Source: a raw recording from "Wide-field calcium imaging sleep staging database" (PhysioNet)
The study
A collection of GCaMP recordings from 12 mice at 16.81 Hz, scored by the authors in 10 s epochs as wake, NREM, REM or artefact, as a database for sleep staging.

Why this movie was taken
It is one recording of many, not picked for what it shows, and may be uneventful; this minute was chosen to hold a change of scored state if there was one. Live widefield calcium imaging of the whole dorsal cortex of mouse Ms4; single cells are not resolved. Front of the brain appears to be up; outside the brain is black. Grey shows GCaMP signal change: mid-grey baseline, white +0.9%, black -0.9%, one contrast throughout, set for this movie alone. Authors' scores: 0-20 s awake, 20-30 s NREM sleep, 30-60 s awake. No stimulus is stated. 504 frames cover 0-60 s, each the mean of 2, enlarged 4-fold. Scale not recorded. The authors processed the data; the whole-brain mean appears to have been removed, so shared slow waves are hidden and regions can look opposed.

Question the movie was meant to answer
Does the spatial pattern or timing of cortical calcium signal differ between epochs scored as wake and as NREM sleep, and if so where and when?

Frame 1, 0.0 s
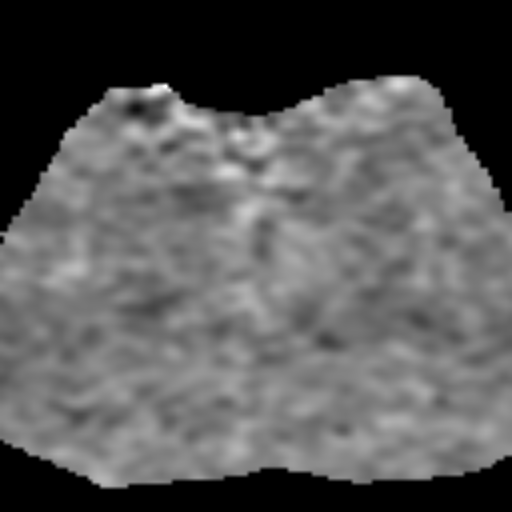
The dorsal cortex of this mouse is a sheet of linked areas in two hemispheres, with frontal and motor cortex toward the nose, somatosensory cortex behind and to the side, retrosplenial cortex along the rear midline and visual cortex at the back. GCaMP brightens when calcium enters active neurons, so each point pools many cell bodies, dendrites and axons (in this lab's mice, probably mostly excitatory cells). In other work, acetylcholine and noradrenaline keep the awake cortex depolarised, so areas fluctuate fairly independently, often in mirror-image pairs joined through the callosum. In NREM sleep that drive falls, and neurons alternate between firing and silence together, producing slow waves. The recording asks whether the pattern or timing changes when the score turns to NREM. With the shared signal apparently removed, only differences between areas can answer that.

The mouse is scored awake, and its cortex sits near its mean: most of both hemispheres shows weak, fine mottling, with no area-sized activation and no clear mirror-image pair. The strongest contrasts crowd the frontal margin and anterior midline, where patches of opposite sign lie side by side. Such small pairs probably reflect large vessels or slight brain movement more than local firing. One instant cannot establish state; timing must do that.

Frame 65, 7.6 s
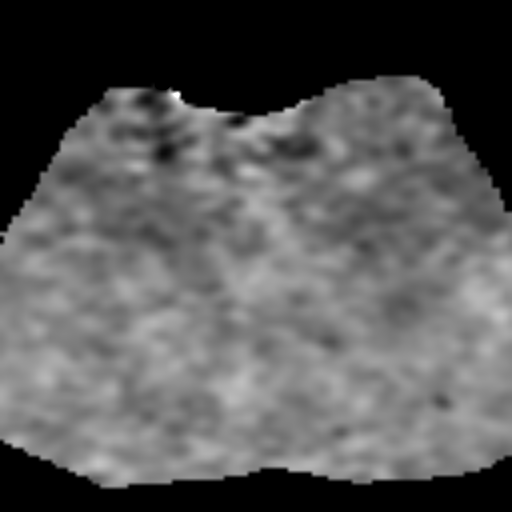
The awake cortex now shows area-sized activity that both hemispheres share, though unequally. From about 1.3 to 4.8 s, somatosensory and neighbouring motor cortex is relatively high while posterior cortex, probably retrosplenial, parietal and medial visual areas, is low, much more strongly in one hemisphere. From 4.9 to 6.1 s the low becomes a mirror pair of parietal-somatosensory patches. Callosal links and common thalamic or arousal input could produce that pairing. With the shared signal apparently removed, neurons there need not have fallen silent; they may simply have risen less.

At 5.4 s visual cortex of one hemisphere flashes to about +0.6%, with a faint partner opposite, and is back near its mean by 5.6 s. That is probably a brief synchronous burst, roughly as short as fast GCaMP decay allows. At 3.2 s the rear margin and midline darken for about 0.1 s while one hemisphere brightens, more like a brief movement than firing.

The pattern breaks up by 6.3 s, and at 7.6 s frontal-motor cortex is slightly below posterior cortex. Thin dark curved lines in posterior cortex are probably vessels. The frontal-margin patches keep flipping sign, which supports a vessel or motion origin. Such swings within wake set the baseline for the NREM epoch.

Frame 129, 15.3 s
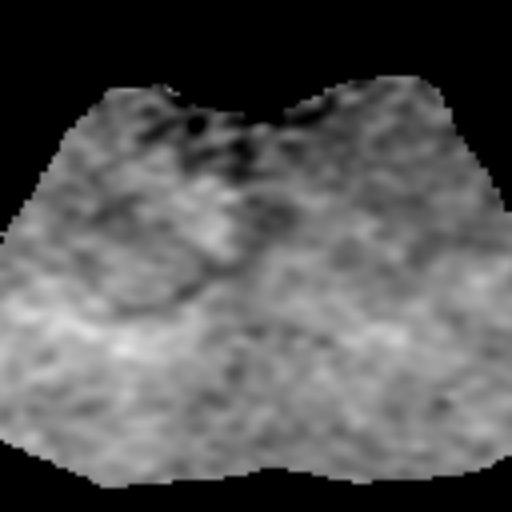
The awake cortex keeps shifting its balance between front and back, with both hemispheres largely taking part. Posterior cortex dips at 8.7-8.9 s, but visual cortex on both sides rises sharply at 9.5-9.7 s before the dip returns at 10.1 s. From about 10.6 to 12.3 s broad patches in probable somatosensory-parietal cortex rise on both sides, peaking at 11.6 s near +0.4 to +0.5% while frontolateral cortex is low. The balance reverses at 13.6 s, when frontal cortex is high on both sides for about 0.1 s. At 14.9 s visual and posterior-lateral cortex rises mainly in one hemisphere, and by 15.3 s a weaker posterior-lateral high remains with frontal cortex low. Fluctuating arousal or movement, shared through thalamic and callosal pathways, could produce this; the shortest events probably reflect brief synchronous firing.

At 15.3 s a patch beside the anterior midline, probably medial motor cortex, is high on one side only, so the hemispheres are not locked together; a neighbouring dark vessel-like line leaves blood or motion possible. The midline strip appears by 11.1 s and outlasts the parietal rise, to 13.6 s. It probably reflects the sagittal sinus, with a delayed blood change after the rise. Because front-back opposition already occurs in scored wake, it would not by itself identify NREM.

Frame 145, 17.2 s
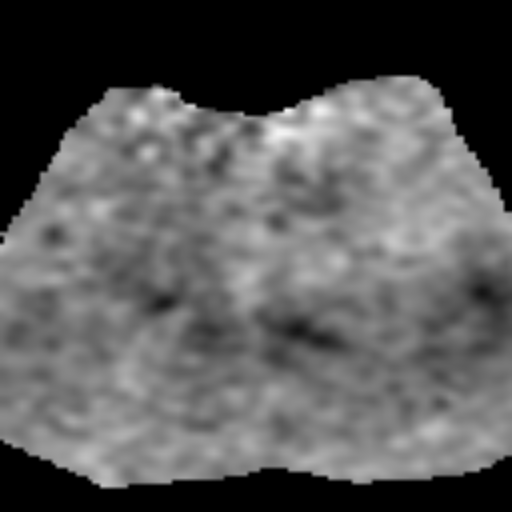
The awake cortex is redistributing activity within fractions of a second, faster than the slow front-back swings, and the two hemispheres often differ. The posterior-lateral high shrinks to one hemisphere's lateral, probably somatosensory, cortex by 15.7-15.9 s while its visual cortex turns low. That visual region stays low at 16.2-16.3 s, then rises in brief pulses, to +0.33% at 16.6 s and, after falling to slightly negative at 16.8 s, to +0.4% at 16.9-17.1 s, when the opposite visual cortex joins and parietal cortex is low on both sides. It is near its mean again by 17.2 s. Brief bursts of local firing, driven by thalamic input and recurrent excitation, could do this. The two pulses lie about 0.4 s apart, within the delta range that marks drowsiness and NREM sleep, but two cannot establish a rhythm.

The one-sided medial motor patch and its adjoining line vanish by 15.4 s, too quickly for a typical blood-volume change, leaving brief firing or movement. The dark streak beside the posterior midline, present from 16.6 s, is probably a vessel. By 17.2 s frontal cortex is modestly higher than a patchy posterior-parietal band.

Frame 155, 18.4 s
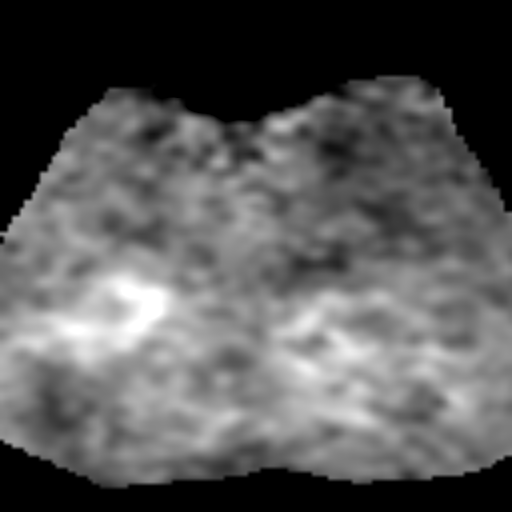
The awake cortex builds an activation of posterior somatosensory or neighbouring parietal cortex on both sides, stronger in one hemisphere. The region was low at 17.4 s while visual cortex behind it pulsed high. By 17.7 s the balance has flipped on both sides, and the rise grows in place to about +0.5% by 18.3-18.4 s in the stronger hemisphere and about half to three-quarters of that opposite, with frontal-motor cortex falling. Thalamic input amplified by recurrent excitation probably recruits many neurons there, and callosal links could engage the partner. The step from visual to parietal cortex looks successive, with no continuous front resolved between them.

The sharp near-white core of the crescent sits where a small dark patch lay at 17.2-17.5 s, so a fixed vessel probably sharpens it. At 18.3 s the rear margin darkens abruptly for about 0.2 s and the frontal margin has just turned dark, as if the brain shifted briefly. A twitch could therefore accompany the event, but the rise began about half a second earlier, so movement alone does not explain it. A local drowsy slow wave remains possible; one event before the scored NREM cannot decide.

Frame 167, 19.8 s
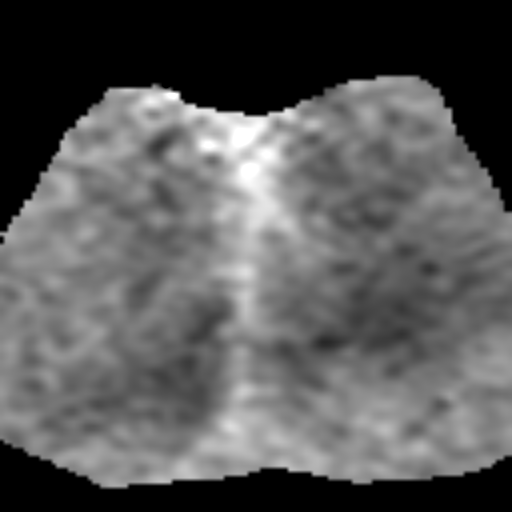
The posterior somatosensory or parietal activation ends as its neurons probably stop firing together. The crescent is still strong at 18.6 s, much weaker by 18.8 s and gone by 19.6 s. It fades largely in place, at a speed plausible for calcium clearance plus GCaMP decay, so this phase gives no support for a travelling wave. Its weaker opposite partner flattens too. By 19.8 s posterior medial cortex on the crescent's side and parietal-somatosensory cortex opposite are relatively low, perhaps from reduced firing after the burst.

Meanwhile the midline brightens, first at its front at 18.6 s, then along nearly its whole length by 19.3 s, and strongly by 19.8 s. The narrow strip follows the sagittal sinus, so it may reflect reduced blood absorption. Alternatively, a fall in calcium shared by both hemispheres could, once the mean is subtracted, make this neuron-poor strip look high. The broader frontal flare could include medial motor firing or brain movement. The shift precedes the NREM score but does not establish sleep onset.

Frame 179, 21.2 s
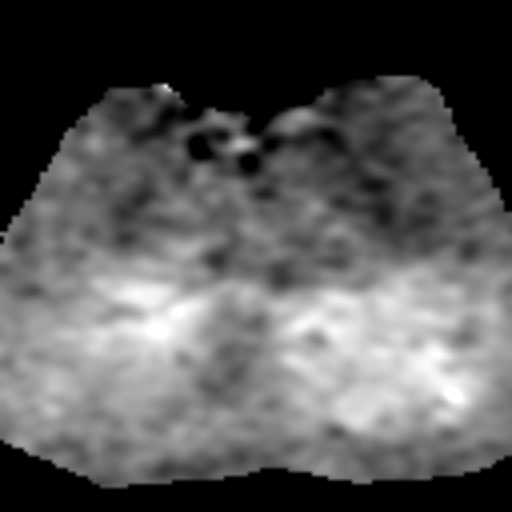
The cortex enters the scored NREM epoch with posterior activity that is strong and shared by both hemispheres. Visual cortex pulses at 20.0, 20.4 and 20.8 s, on both sides but more strongly in one. From 20.8 s the activation moves forward over about half a second, gradually in one hemisphere and in a step in the other, and by 21.2 s it is strongest in probable parietal and posterior somatosensory cortex, while frontal-motor cortex, the back edge and midline retrosplenial cortex are relatively low. As arousal drive falls, recurrent, callosal and thalamocortical links could recruit these areas together, as in a slow-wave up state. The forward shift favours spread or successive recruitment.

The three pulses lie about 0.4 s apart, a delta-range spacing, but pulses 0.4 s apart also appeared in scored wake and three are too few to show a sleep rhythm.

The midline strip is bright to 20.0 s, weak at 20.3 s, back at 20.5 s and gone by 20.8 s. That flicker is faster than ordinary blood-volume change, so my earlier blood explanation cannot cover all of it. A hidden cortex-wide calcium oscillation, inverted there by mean subtraction, or brain movement could add it. Front-back opposition itself already occurred in wake.

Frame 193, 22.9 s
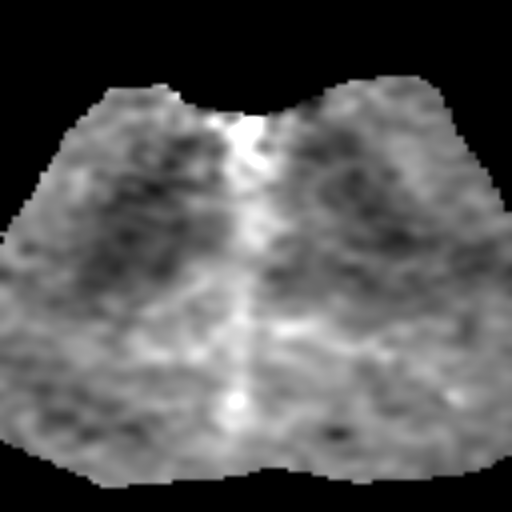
The shared posterior activation peaks and then collapses within about a second, still inside the scored NREM epoch. Parietal and neighbouring posterior somatosensory cortex reaches about +0.6% on both sides at 21.4-21.5 s and is nearly down to its mean by 22.4 s, probably as firing ends and GCaMP decays. It does not simply fade in place: from 21.2 to 22.9 s the border between low motor-somatosensory cortex and the posterior high retreats steadily backward in both hemispheres, as if a wave of reduced activity, or a delayed blood change, followed the burst. At 22.9 s a modest high remains in posterior medial cortex. The visual area behind the burst dips in one hemisphere only, so the partnership is incomplete.

The sharp streaks outlast the broad rise, still bright at 22.2 s when tissue between them has returned to its mean. Vessels whose blood content lags the firing would do this. As the burst wanes, the midline strip returns from 21.9 s and peaks at 22.9 s, about 1.4 s after the burst. In other mice, cortical blood volume lags firing by about 1.2 s in wake and much the same in NREM (PMC7758068), so a blood contribution gains support; a widespread calcium fall, inverted there by mean subtraction, remains possible.

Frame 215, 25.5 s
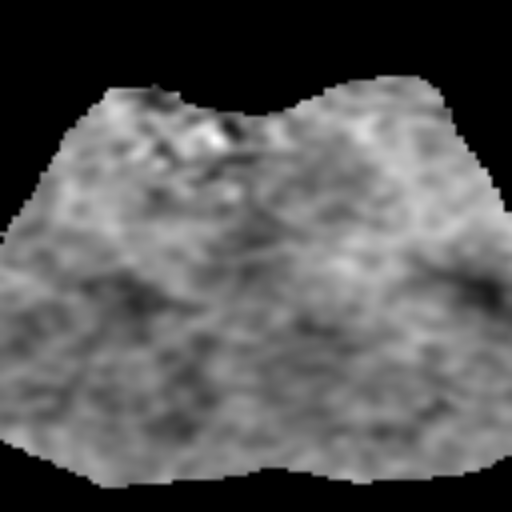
The scored NREM cortex lets its posterior activation die away and then reverses its front-back balance. At 23.3-23.4 s parietal and posterior medial cortex is slightly higher on both sides, about +0.15 to +0.2%, or a third of the earlier peak. Thin bright lines carry much of it, so vessels probably contribute, and it is too weak to count as a second up state. By 23.7-24.0 s it has gone, and from 24.1 to 24.9 s parietal and somatosensory cortex is low on both sides, about -0.2%, while frontal cortex rises.

At 24.7 s visual cortex of one hemisphere rises for about 0.1 s; its partner barely changes. The low patches persist beyond it. By 25.0 s one hemisphere's medial part has recovered, leaving a lateral focus, so the pairing becomes asymmetric. By 25.5 s frontolateral cortex on both sides exceeds posterior cortex. Reduced firing after the burst could explain the patches, with local down states smoothed by GCaMP; delayed blood absorption is another possibility. The midline strip weakens gradually and is gone by 25.5 s, a course slow enough to keep a blood contribution plausible.

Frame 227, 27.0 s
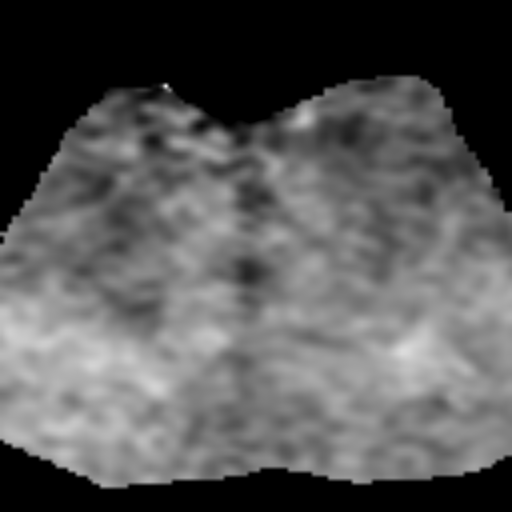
The scored NREM cortex goes quiet, then produces an abrupt, one-sided posterior activation. By 26.2-26.5 s most areas lie near their mean. At 26.7 s visual and posterior medial cortex of one hemisphere jumps within about 0.1 s to +0.7%, with a sharp edge at the midline, while its opposite partner rises a third as much or less. It holds to 26.8 s and falls to +0.2% by 27.0 s, when lateral posterior cortex opposite is modestly high, with frontal cortex low on both sides. A local up state probably recruited these neurons through recurrent excitation. The later opposite rise is slow for direct callosal conduction, so it may be separate. The fall is slightly faster than the half-decay of about 0.14 s measured in one GCaMP6f mouse line (PMC4177405); subtraction of a wider rise could quicken it.

The low somatosensory-parietal patch on the burst's side deepens at 25.8-26.0 s, outlasts its partner and persists weakly to 26.6 s. That is long for one down state, and the patch overlaps the site of the crescent's sharp core at 18.4 s, so a vessel probably contributes. The midline, spottily dark from 26.0 s, could reflect blood or an inverted shared calcium rise.

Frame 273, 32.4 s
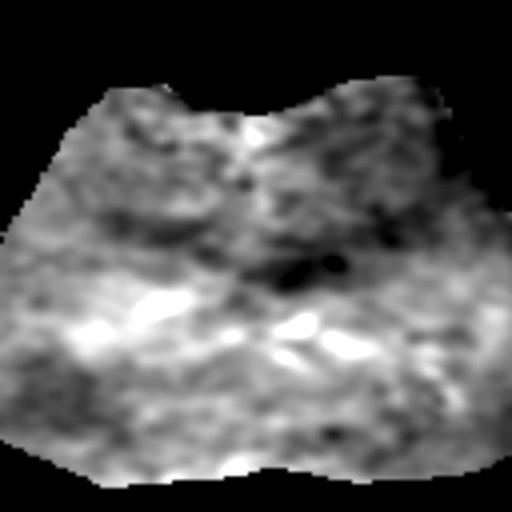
The cortex crosses the scored change to wake at 30 s without a switch in pattern: posterior bursts continue on both sides of it. In scored NREM, parietal and neighbouring somatosensory cortex rises on both sides at 27.2-27.3 s, about half a second after the one-sided visual burst, and stays high to about 28.0 s. After a lull at 28.7-28.9 s, visual cortex rises on both sides at 29.0 s, to +0.8% in the leading hemisphere and half that opposite, and fades within 0.3 s. Parietal cortex rises again by 29.8-29.9 s, before the boundary.

In scored wake, visual cortex pulses as strongly at 30.3, 30.9 and 31.7 s, roughly 0.6-0.8 s apart, with a broad, smooth parietal burst on both sides at 31.5 s. Recurrent and callosal excitation could produce both, and the alternation of visual and parietal bursts suggests that posterior areas recruit one another in turn. So pulses at this spacing do not separate the states.

By 32.4 s the opposition is the strongest yet, but probably not all neuronal. Hard-edged patches recur near their 27.9 and 30.1 s sites, as fixed vessels would. One frontolateral margin turns very dark, and the rear margin jumps from dark to bright at 32.3-32.4 s, which suggests that the brain moved. A body movement on waking could also excite sensorimotor cortex, though no behaviour is shown.

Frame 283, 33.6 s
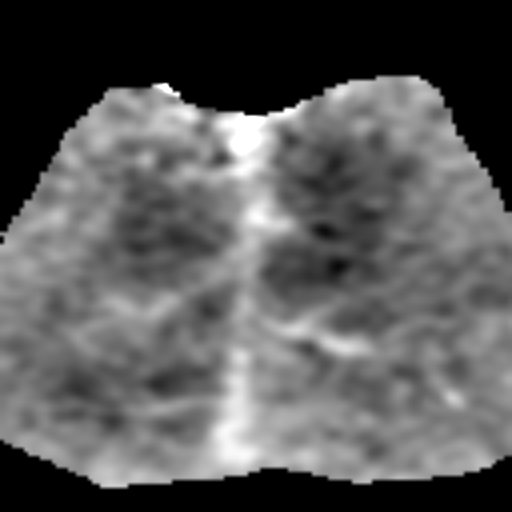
The scored-awake cortex loses its strong front-back opposition within about a second and settles into a vessel-and-midline pattern. Parietal contrast peaks at 32.7 s, then falls quickly between 32.9 and 33.3 s. The frontolateral margin recovers by 33.3 s, as expected if the brain returned to position. The hard-edged patches thin to curved bright lines at the same sites, which strengthens the vessel reading, while the loss of the broader parietal rise probably also reflects firing that ended and GCaMP decay.

As the burst ends, the midline strip brightens from 32.9 s and peaks along its length at 33.4 s, about 0.7 s after the parietal peak. Motor-somatosensory cortex, already low on both sides during the burst, stays low to 33.6 s but is recovering, so it does not fall as the strip appears. Bright lines that join the strip look like veins draining to the sagittal sinus. Because veins and sinus hold no neurons and brighten after the tissue, a delayed blood change left by imperfect correction fits well; a hidden calcium fall across cortex or movement remains possible. The sequence resembles 21.9-22.9 s in scored NREM, so this pattern does not separate the states.

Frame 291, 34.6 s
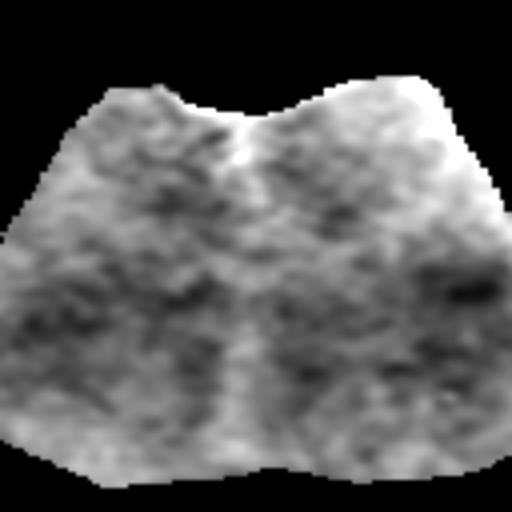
The scored-awake cortex reverses its balance: frontolateral cortex becomes high and a parietal-somatosensory band low on both sides, opposite to the burst at 31.5 s. The motor-somatosensory dip fades only by about 34.4 s. In the hemisphere that will show the stronger frontal rise, the low shifts backward from 33.2 to 34.1 s, toward parietal cortex, where a second, deeper low has formed by 34.4-34.8 s; in the other hemisphere parietal cortex turns low in place. Activity may therefore fall in a wave on one side, though recovery in front and a new low behind would look similar. Frontolateral cortex brightens from 34.2 s and is off the bright end of the scale along its margin by 34.5 s.

The paired low band suggests shared callosal or thalamic control. The rise is strongly one-sided; it could be motor or orofacial sensory firing during a face movement, as facial movements in awake mice go with raised motor and somatosensory calcium (PMC9653484), with the neighbouring low partly a product of mean subtraction. Because it is brightest at the margin, brain movement probably contributes.

The vein-like lines vanish by 34.5 s, but the midline strip outlasts the motor-somatosensory dip, so that dip alone does not explain it.

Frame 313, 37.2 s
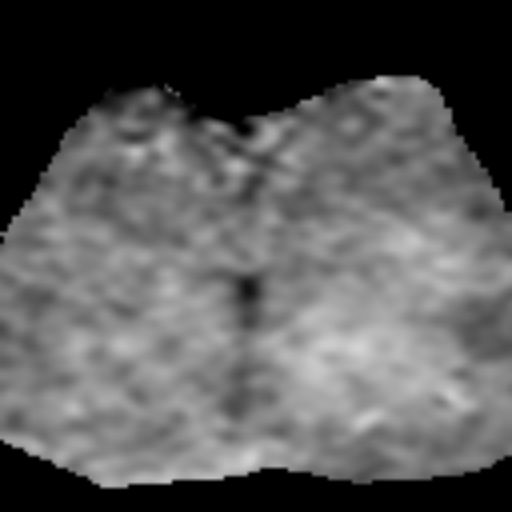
The scored-awake cortex holds its frontal-high, parietal-low balance for about two seconds, then lets it go in steps. At 35.1-35.4 s the parietal-somatosensory band is low on both sides, and paired low patches appear in probable medial motor cortex, so callosal or thalamic control still seems shared. The rise stays one-sided. Its margin dims from 35.5 s, leaving a focus inside probable anterior somatosensory cortex, sharpest at 35.8 s and weakening by 36.4 s. Movement of the brain edge would not easily leave that focus, so local firing, perhaps sensory feedback from a movement, gains support over my earlier emphasis on motion. The frontal rise returns weakly at 36.7-36.9 s.

At 36.0 s visual cortex of the opposite hemisphere rises for about 0.2 s, a brief burst like those before it but weaker. The low band recedes more slowly; a compact patch opposite the rise darkens again at 36.7 s, but it lies on the site of earlier sharp patches, so a vessel probably contributes. By 37.2 s it and the frontal rise have flattened, while parietal cortex on the formerly active side is modestly high.

The midline strip is gone by 35.5 s and already slightly dark by 35.8-36.1 s, becoming patchily dark at 37.2 s. Delayed blood inflow or an inverted shared calcium rise could explain this.

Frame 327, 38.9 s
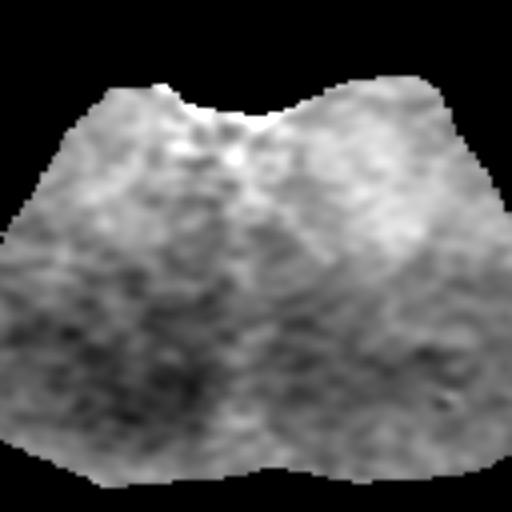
The scored-awake cortex swings from weakly posterior-high to strongly frontal-high within about a second, and both hemispheres take part. At 37.5–37.8 s somatosensory-parietal cortex is modestly high on both sides and frontal-motor cortex low; the contrast flattens by 38.1 s. Posterior cortex is lower by 38.3 s, and by 38.9 s frontal-motor and anterior somatosensory cortex is broadly high on both sides, most strongly in the hemisphere that led at 34–36 s. Thalamic or arousal input before or during movement could recruit these neurons. The smooth interior rise favours firing, though the margin, off the bright end of the scale, suggests brain movement too.

In the opposite hemisphere visual cortex is already low at 37.5 s, nearly recovers at 38.1 s, then falls again more widely by 38.3 s, so posterior areas are not simply mirrored. Mean subtraction may exaggerate this dip.

The dark midline spots vanish between 37.5 and 37.8 s, too quickly for ordinary blood clearance, so my delayed-inflow explanation weakens; movement or an inverted shared calcium signal fits better.

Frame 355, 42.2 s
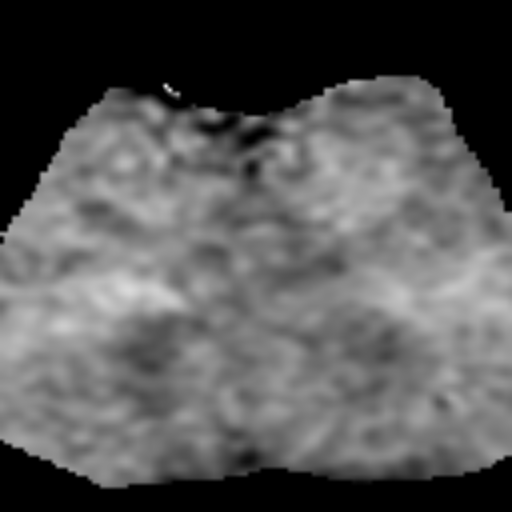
The scored-awake cortex repeats its frontal activation, with less bilateral sharing by the last rise, then shifts activity to probable posterior somatosensory cortex. Frontal-motor and anterior somatosensory cortex peaks at 39.1-39.2 s, eases by 39.6 s, rises on both sides again at 39.8 s, flattens by 40.6 s, returns on both sides at 40.9 s, and rises by 41.7 s mainly in the hemisphere that led before. The main peaks lie 0.7-1.1 s apart, more like repeated movement-related or arousal input than a steady rhythm.

Visual cortex opposite the leading hemisphere is deeply low at 39.2 s, returns to its mean at 39.5 s while parietal cortex stays low, and falls again at 39.8, 40.4 and 40.8 s. Because these falls largely coincide with frontal rises, mean subtraction probably exaggerates them, and separate posterior control is less certain.

At 42.0-42.2 s the rear margin flips from bright to dark within 0.1-0.2 s, as if the brain shifted briefly, just after the frontal rise ends. By 42.2 s a somatosensory band is high on both sides, more strongly opposite the earlier leader, perhaps through sensory feedback from a movement. Paired parietal low patches persist from 41.6 s although the frontal rise has faded, suggesting lasting reduced firing or blood absorption rather than subtraction of that rise alone.

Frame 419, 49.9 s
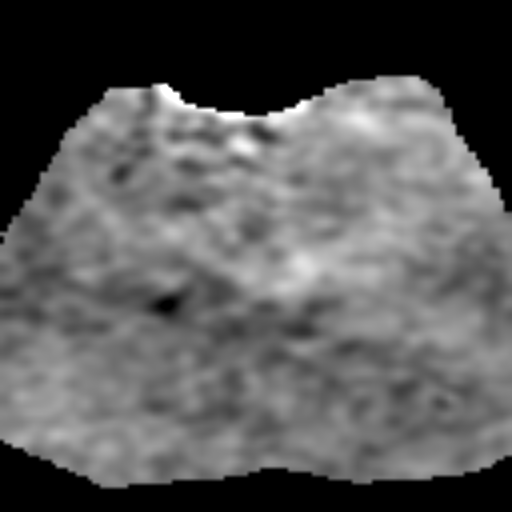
The scored-awake cortex again moves between paired and one-sided activity. The somatosensory band lasts to about 42.9 s, becoming one-sided at 42.7 s, and flattens by 43.5 s. By 44.7-44.9 s the formerly high posterior somatosensory cortex and neighbouring parietal cortex is low on both sides, more so opposite the earlier frontal leader. That leader's frontal-motor and anterior somatosensory cortex rises moderately at 45.3-46.0 s, weaker than its 39.2 s peak. By 47.4 s a motor-somatosensory band is high across both hemispheres while frontolateral and posterior cortex is low, and at 48.5 s the deepest parietal low lies on the leader's side. Shared callosal and thalamic input could set the paired bands, with local inhibition or movement-related drive shifting their strength between sides.

Because the parietal low nearly vanishes and returns, recurrent lulls fit better than the single lasting reduction I suggested.

From 48.7 s a patch beside the midline on the leader's side, probably medial sensorimotor cortex, stays high for over a second, long enough to suggest sustained local firing. At 49.9 s the compact dark somatosensory spot opposite lies where sharp patches, bright or dark, have recurred since 5.0 s, so it is probably a vessel; the saturated frontal margin suggests movement as well.

